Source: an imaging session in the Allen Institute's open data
# In one mouse, VIP cells of visual cortex answer a missing image more strongly as the hour goes on

A mouse worked at a visual task for about 17 minutes, gave up for 33, and then went back to work for the last 10. The images kept flashing throughout, and now and then one was left out. A group of inhibitory neurons in her primary visual cortex responded to those gaps, and did not get used to them. Their response was nearly four times larger in the last third of the hour than in the first. The increase was well under way before she resumed work.

These neurons were VIP cells, named for the vasoactive intestinal peptide they express. Although the images were only in their third session, the cells behaved as VIP cells do with familiar ones: activity climbed during the blanks, and each image cut it off. The cells joined that climb in a stable order, and its timing hardly changed. Its size varied with the hour, with running and with the mouse's engagement, and it shrank when she stopped to drink.

## The circuit and the experiment

Other work has shown that VIP cells mainly inhibit another class of inhibitory neuron, the somatostatin cells, which in turn inhibit the dendrites of excitatory cells. VIP activity can therefore release the local circuit from inhibition. Somatostatin cells inhibit VIP cells in return, so the two classes compete. VIP cells in visual cortex are activated by running and favour weak stimuli over strong ones (Millman et al., eLife 2020). In the task used here, novel images excite them, whereas familiar images suppress them and leave them to ramp up between flashes (Garrett et al., eLife 2020).

This session followed 37 VIP cells, a few of which may be branches rather than cell bodies, for 75 minutes with the calcium indicator GCaMP6f. They lay in one plane of layer 2/3, 175 µm deep, in a field about 350 by 400 µm. The mouse, a female nearly seven months old, was head-fixed on a running disc. One of eight natural images appeared for 250 ms, followed by 500 ms of grey, and repeated until it changed to another. Licking after a change earned water. On 167 occasions a repeat was omitted, stretching the grey to 1.25 seconds. The mouse had trained on other images and had met this set in two earlier sessions.

She caught 36 of 59 changes in the first bout of work, 1 of 176 during the break, and 33 of 45 in the second bout. While working she also licked on 5 of 13 sham changes, so she was not very selective. The break was not sleep, as she kept running for most of it.

Activity is given as the percentage rise in fluorescence above a quiet baseline, averaged over all 37 cells unless stated otherwise. A little screen light reached the microscope, and was subtracted along with the glow of the tissue around each cell.

## A climb that every image interrupts

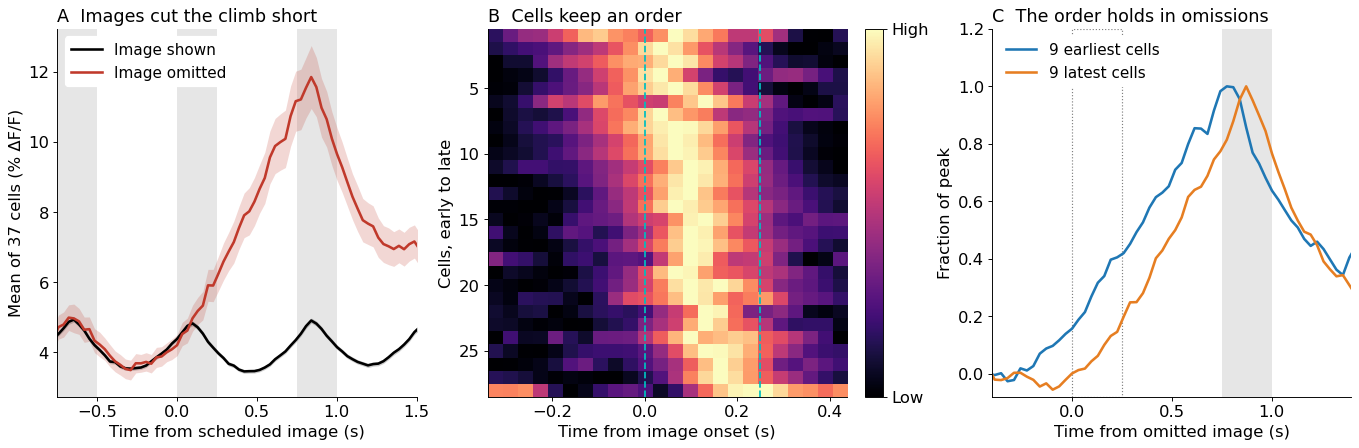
*Grey bands, or dashed lines in B, mark images. The dotted box marks an omitted one. Shading around curves is the standard error.*

**1. By the third session, the images act as a brake.** The population began to brighten about 290 ms before each image, peaked about 100 ms after its onset, and then fell while the image was still on the screen. This swing measured 1.3%. Eighteen cells rose reliably before the image arrived, and 32 fell after it.

An omission showed what the image had been holding back. Activity kept climbing to 8.3% above its trough, more than six times the usual swing, and turned down about 90 ms after the next image appeared. Omissions excited 34 of the 37 cells and suppressed none. The traces for shown and omitted images separated about 130 ms after the scheduled onset.

A trace of excitation by images remained. While the mouse was working, a changed image produced a brief rise of 1.8%, against 0.7% for a repeat, and nine cells distinguished the two. Then the changed image suppressed the population as well.

The probable mechanism is that each image recruits inhibition, perhaps from somatostatin cells, and VIP cells escape as it fades. This requires no detector of missing events. Electrical recordings in the same task likewise show visual cortical firing that ramps straight through the omission (Nitzan and Buzsáki, Science Advances 2025). The climb here steepened, from 2.4% per second just before the scheduled image to 7.8% just after. That need not reflect expectation: calcium accumulates, so even a straight ramp in firing would bend upward.

**2. The cells join the climb in a stable order.** Twenty-eight cells followed the rhythm clearly enough to be timed. The nine earliest peaked about 65 ms after image onset and the nine latest at about 160 ms, with the rest filling the range between. Each cell's timing in the first half hour predicted its timing in the second (correlation 0.73).

The late cells could be mistaken for visually driven neurons, since they rise mostly after the image appears. But they rose just as much at that moment when the image was omitted: 0.8% without it and 0.7% with it. They were late starters on the same climb.

The longer blank of an omission stretched the order out. The early group reached a quarter of its peak 0.10 seconds after the scheduled onset, and the late group at 0.36 seconds. Among 20 strongly responding cells, order in ordinary cycles predicted order in omissions (rank correlation 0.82). The early cells were also the first to turn down when the image returned.

A shared rising drive acting on cells with different thresholds would produce such a sequence. Thresholds alone do not explain why late starters are also late to stop. Differences in how quickly calcium builds up in each cell may contribute.

## The same omission, very different answers

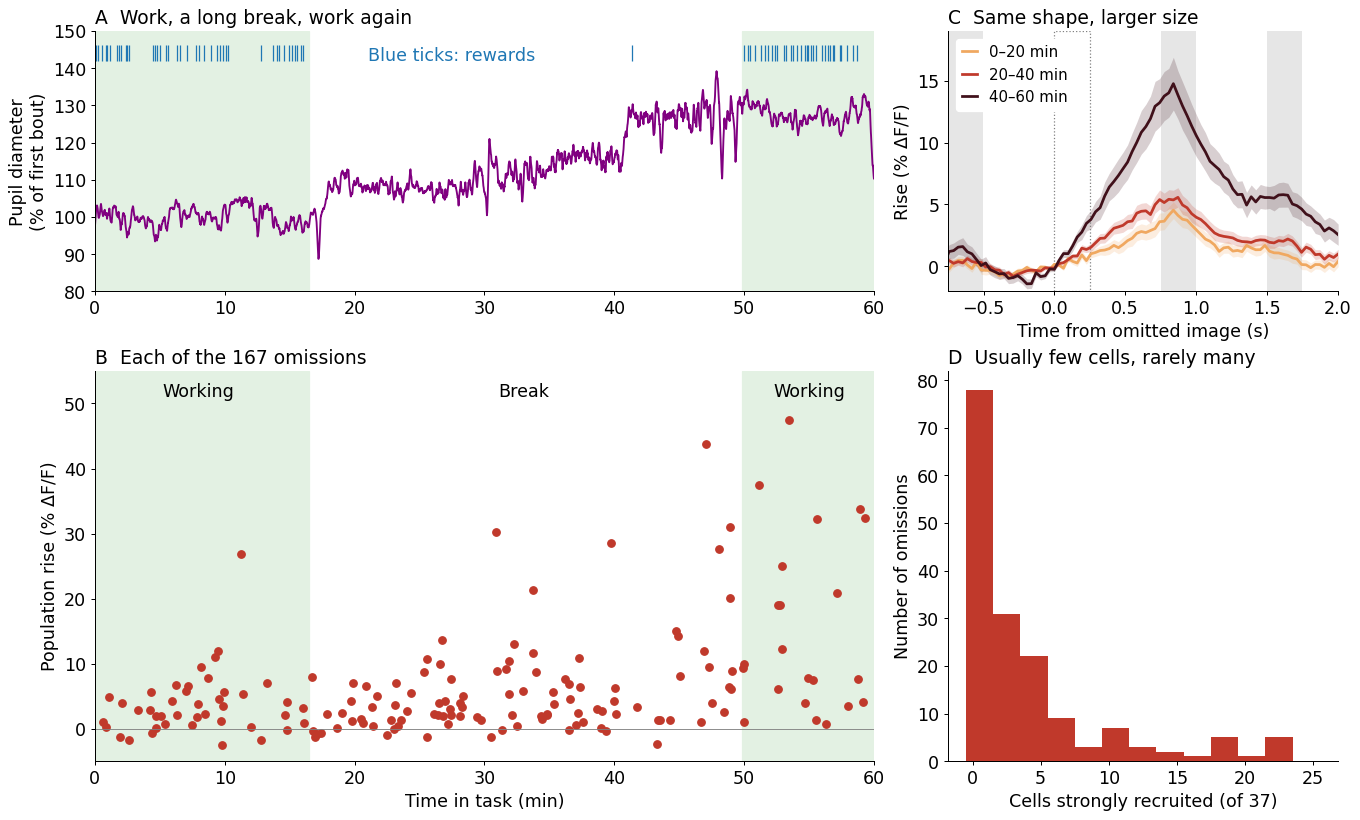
*Green marks the two bouts of work. In C, grey bands mark images and the dotted box the omission.*

**3. The omission response grows nearly fourfold within the hour.** It averaged 3.4%, 5.0% and 12.9% in successive 20-minute periods, and the median rose from 2.3% to 7.9%. It grew in 33 of the 37 cells while keeping much the same shape. The ordinary climb between images changed less over those periods, measuring 0.8%, 0.5% and 1.1%, although at matched running speed it more than doubled between the two bouts of work.

Engagement alone does not account for the growth. The two bouts of work gave very different responses, 3.7% and 15.6%. In the last nine minutes of the break, while the mouse was still ignoring nearly every change, the response had already reached 10.8%. Running does not account for it either. Among omissions that found her running, the two bouts gave 4.1% and 17.5%. Response size was unrelated to quick sideways movements of the brain (correlation 0.04).

Two rivals remain. The first is arousal. Her pupil was 27% wider in the second bout than in the first, and it widened abruptly around minute 41. Pupil size and elapsed time were so closely linked (correlation 0.91) that one session cannot separate them. The second is a slow shift of focus, plausible because the field crept about 17 µm sideways during the hour. Cells whose resting brightness increased showed the most growth, from 3.0% to 17.4%. Yet the 20 cells that dimmed also grew, from 3.7% to 9.0%, and the response of the surrounding tissue more than tripled. Drift may have altered the size of the effect but is unlikely to have created it.

Nitzan and Buzsáki also reported that firing during omissions increases gradually through a session, using electrodes, which have no focus to lose. My guess is that a slow change in neuromodulation brings VIP cells closer to threshold, which matters most when the climb has time to run. Continued familiarisation with the images is another candidate.

**4. Most omissions strongly recruit a few cells, and a rare one recruits most of them.** Although nearly every cell responded on average, the average describes few individual omissions. The median population rise was 3.9% and the largest was 47%. The strongest tenth of omissions supplied 45% of the summed response.

Call a cell strongly recruited when its rise exceeds 99% of those it shows in ordinary cycles. By this standard, 78 of the 167 omissions recruited one cell or none. Nine recruited more than half the population, up to 23 cells, and all nine came in the last 13 minutes. If cells had responded independently, with the same odds they showed in each phase of the session, about 36 omissions would have been that quiet. Even one majority event would have appeared in only about one session in a hundred.

Small responses persisted late in the hour, often just after a drink. In the second bout, the ten omissions within six seconds of a reward averaged 5%, and the other eleven 27%. Nor did giant bursts need an omission: similar ones occurred on the grey screen and during the film that followed the task.

The cells thus tend to succeed or fail together, and their targets should receive an occasional large pulse of inhibition among many weak ones. A fluctuating shared input could do this. So could the competition with somatostatin cells: once enough VIP cells fire, they would silence their own inhibitors and let the rest join in. The indicator also exaggerates bursts, so the contrast in spikes may be smaller.

## Work, running and reward

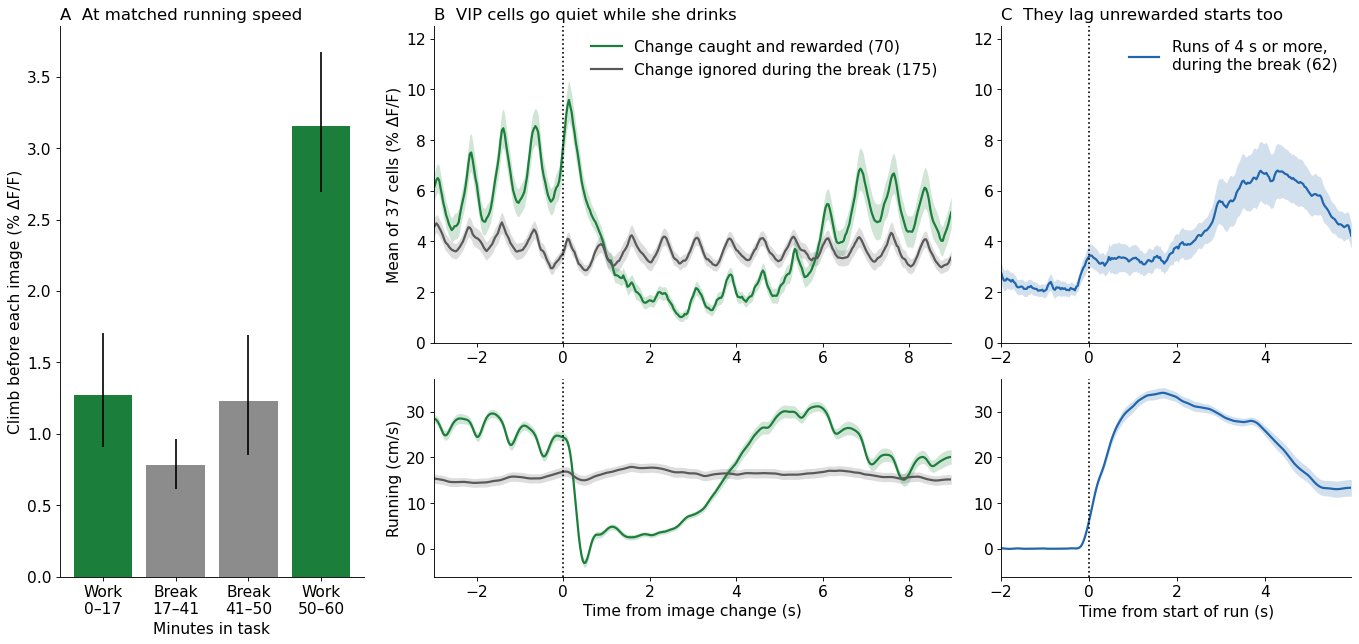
*Lines in A are 95% confidence intervals. Shading in B and C is the standard error.*

**5. The ordinary climb is larger during work, beyond the effect of running speed.** Running raised activity, as expected of VIP cells. During the break the population stood at 3.8% when the mouse ran and 2.4% when she was still. But the link was loose. Only ten cells reliably increased with speed, one decreased, and the median cell's correlation with speed was 0.02. The 13 omissions that fell during stillness produced an average rise of 7.7%.

The return to work allowed a cleaner comparison. At matched running speeds of about 23 cm/s, the climb before each image rose from 1.2% in the last part of the break to 3.2% in the second bout. Pupil diameter in these two samples differed by about 1%. While working she also slowed briefly after each flash, but the difference held in cycles of steady running. Earlier in the hour, quitting brought a smaller and less certain fall, from 1.3% to 0.8%.

The climb said less about single decisions. Within the working bouts, it was 2.3% before caught changes and 1.4% before missed ones, but that difference fell short of significance once bout and running speed were allowed for.

A task-dependent input, from higher cortex or from cholinergic neurons, is a plausible source. Acetylcholine is known to excite VIP cells directly in somatosensory cortex (Gasselin et al., Neuron 2021). Such an input would make disinhibition strongest just as each image arrives, and more so when the mouse cares what it shows.

**6. A reward is followed by several seconds of quiet, much like any other stop.** After a caught change, the population fell from 6.8% to 2.0%, measured 1.5 to 3.5 seconds later. All 37 cells declined, 29 of them reliably, and none was reliably excited by the water. Unrewarded changes had little such effect. Activity moved from 4.1% to 3.8% after those ignored during the break, and from 5.7% to 5.0% after those missed during work.

This contrasts with the cortex-wide activation of VIP cells by reward reported in mice learning an auditory task (Szadai et al., eLife 2022). One possible reason is that water after a correct lick holds little surprise for a well-trained mouse.

The fall may simply reflect stopping to drink, since spontaneous stops during the break brought activity down to a similar level. The cells then recovered more slowly than the mouse. Running was halfway back 3.6 seconds after the change, whereas the VIP cells needed 6.0 seconds. But that lag did not need a reward either. When she set off on sustained runs during the break, activity took a small immediate step and reached half its full rise 2.3 seconds after running did. Much of the drive that accompanies running therefore seems to build over seconds, as a neuromodulator might.

## What the cells share

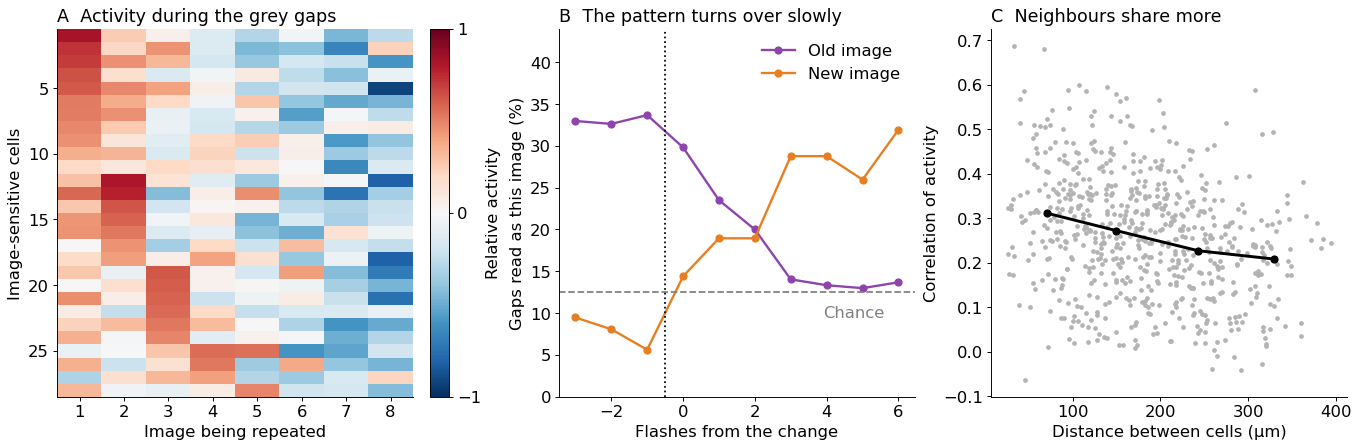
*In A, red is above and blue below each cell's usual activity. In B, zero is the gap after the first flash of a new image. In C, each dot is a pair of cells.*

**7. Activity in the grey gaps depends on which image is being repeated.** The screen was identical in every gap, yet 28 of the 37 cells held different levels of activity depending on the surrounding image. Population activity ranged about twofold across the eight images, from 2.3% to 4.9%, and the climb from 0.6% to 1.4%. The cells largely agreed, with 24 of the 28 favouring one of three images, but they also had individual preferences that lasted from the first half hour to the second.

The pattern in a single gap identified the image 32% of the time in held-out stretches of the session, where chance is 12.5%. Averaged over a run of repeats, it did so 45% of the time. Accuracy was about the same during work and during the break. The pupil and the surrounding tissue carried weaker traces of the image, but allowing for pupil size, running and brain movement left the cells' accuracy unchanged.

The fluorescence pattern turned over slowly. In the gap after a new image first appeared, it still pointed to the old image twice as often as to the new one, 30% against 14%, and the new image clearly took over only at its fourth flash. Yet the fresh rise within that first gap already favoured the new image, 17% against 10%.

The slow turnover is therefore more probably lingering calcium than a memory. After an omission, about half the signal vanished in 0.3 seconds, but a tenth remained two seconds later. The additional rise during an omission identified the image only 15% of the time, although 167 omissions are too few to exclude a weak signal. Each image probably sets its own balance of excitation and inhibition on each cell.

**8. The whole field fluctuates together, and neighbours somewhat more so.** Of 666 pairs of cells, 660 were positively correlated from one image cycle to the next, and a single shared fluctuation accounted for 30% of the variance. Correlation averaged 0.31 for cells 25 to 100 µm apart and 0.21 for cells more than 300 µm apart. This decline exceeded what shuffled positions produced, and it remained after allowing for running, pupil size and omissions.

Neighbours were no more alike in their timing than distant cells, and only slightly more alike in image preference. The likely arrangement is a broad common input plus a weaker local one, perhaps from nearby excitatory cells. Stray fluorescence from the branches of neighbouring VIP cells could supply part of the local component.

## What this session suggests

In this mouse, VIP cells kept a nearly fixed schedule at a highly variable strength. The stimulus set the schedule: an image suppressed them, and they returned in order during the blank. The strength followed the animal's state, over seconds as she stopped and ran, and over minutes as she quit and resumed work. It also grew over the whole hour. A cell downstream could hardly read the size of an omission response as a measure of surprise, since the same event could strongly recruit no cells or most of them.

These are observations from one plane in one animal, with a single break from work. Somatostatin cells, excitatory cells and neuromodulators were not recorded, so their roles above are inferences. Recording somatostatin cells alongside would test the central guess, that the giant responses late in the hour are the moments when their inhibition gives way.

